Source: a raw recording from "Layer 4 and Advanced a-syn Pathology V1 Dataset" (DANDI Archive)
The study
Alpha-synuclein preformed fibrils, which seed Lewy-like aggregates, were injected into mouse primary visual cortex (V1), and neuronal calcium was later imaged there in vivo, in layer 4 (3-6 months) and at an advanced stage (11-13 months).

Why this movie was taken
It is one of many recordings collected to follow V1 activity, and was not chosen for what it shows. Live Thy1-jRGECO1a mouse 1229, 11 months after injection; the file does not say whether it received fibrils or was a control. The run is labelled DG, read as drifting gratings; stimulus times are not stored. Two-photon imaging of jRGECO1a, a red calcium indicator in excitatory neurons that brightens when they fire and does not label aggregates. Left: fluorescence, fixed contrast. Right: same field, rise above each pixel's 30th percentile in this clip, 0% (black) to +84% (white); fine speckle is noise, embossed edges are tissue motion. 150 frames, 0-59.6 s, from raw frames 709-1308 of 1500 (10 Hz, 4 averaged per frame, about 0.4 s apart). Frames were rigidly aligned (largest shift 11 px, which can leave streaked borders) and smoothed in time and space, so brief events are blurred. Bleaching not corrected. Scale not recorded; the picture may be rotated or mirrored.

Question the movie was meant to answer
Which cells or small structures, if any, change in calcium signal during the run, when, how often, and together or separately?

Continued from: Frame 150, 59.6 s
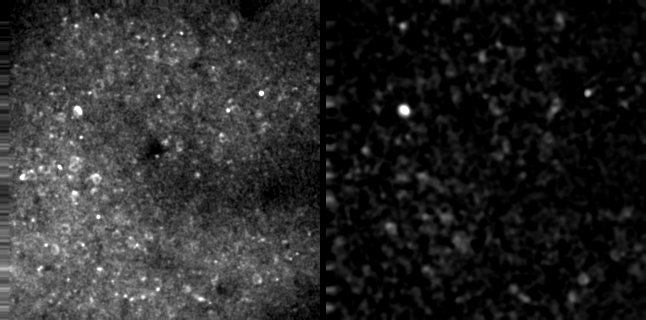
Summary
Excitatory neurons in visual cortex admit calcium when they spike, and jRGECO1a reports this as soma brightening that fades as calcium is cleared. Here they fired in small, changing sets against a mostly quiet population. The most regular cell was the left-hand ring, the middle of a trio: it peaked at 0.8, 5.2, 8.8, 12.8, 20.8, 29.2, 32.4, 36.8, 40.8, 44.8, 48.8, 53.2 and 56.4 s, with weak rises near 17 and 25 s, so it fell on almost every step of a 4 s cycle. A patch touching it followed it closely, and a small cell across the field often did. The outer neighbour had about ten irregular bouts before 31 s and was raised from about 30 to 37.6 s; the inner neighbour was strongest near 43.6, 47.2, 52.4-53.2, 56 and 59.6 s. Broader events came at 12.4, 31.2 and 52.4 s, with quiet spells near 14, 26.8, 38.8 and 54.4 s. The tissue held one plane until about 31 s, was displaced at 31.2-36.4 s, settled on a slightly different plane, and was displaced again at about 48.8-52.0 s. The 12.4 s event therefore probably was shared firing; the later two mix firing with motion.

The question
The movie answers this largely. Selected somata clearly change and do so repeatedly, each bout lasting roughly one to a few seconds. The left-hand ring has about thirteen clear bouts in a minute on a 4 s beat; other cells fire less regularly. The ring and its outer neighbour are almost uncorrelated while the plane is stable, so they act separately. The best evidence of firing together is at 12.4 s, when two distant cells and several others rise without any movement; 15.2 s is a smaller example. Counts and synchrony are unreliable at 31.2-36.4 and 48.8-52.0 s, where cells such as the bright lower-right soma come and go with depth. Compact puncta also change, but with focus rather than activity. The 4 s beat fits a repeating grating: another grating run of this mouse shows it in the neuropil and several cells, and a spontaneous run of this mouse has no cell that follows it strongly. Without stimulus times or group identity, direction tuning and fibril effects cannot be judged.

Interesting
The ring follows nearly every 4 s step while its neighbours, a few cell widths away, do not. It may be broadly tuned or respond to each stimulus onset, whereas they may prefer particular directions. I am fairly sure of the rhythm, but its link to gratings is inferred. Aligning the trace to grating times would test it, and would show whether its variable peak size reflects direction.

Neuropil rises occur both without displacement (12.4, 20.4 s) and with it (36.4, 52.4 s). The latter are larger and are followed by the deepest quiet of the run, at 38.8 and 54.8 s. Locomotion or arousal could both move the brain and drive neurons; the association is clear, the shared cause speculative. Recording running and pupil size, with a calcium-insensitive reference fluorophore, would separate them.

Some compact puncta keep elevated signals that follow focus rather than somatic activity. They could be lysosomal indicator, as seen in other jRGECO1a neurons (PMC4846379), lipofuscin or neurites. I am fairly confident they do not behave like spiking somata, but their identity is unknown. Spectral or lifetime imaging, unlabelled age-matched mice, and later lysosome and phosphorylated alpha-synuclein staining could identify them.

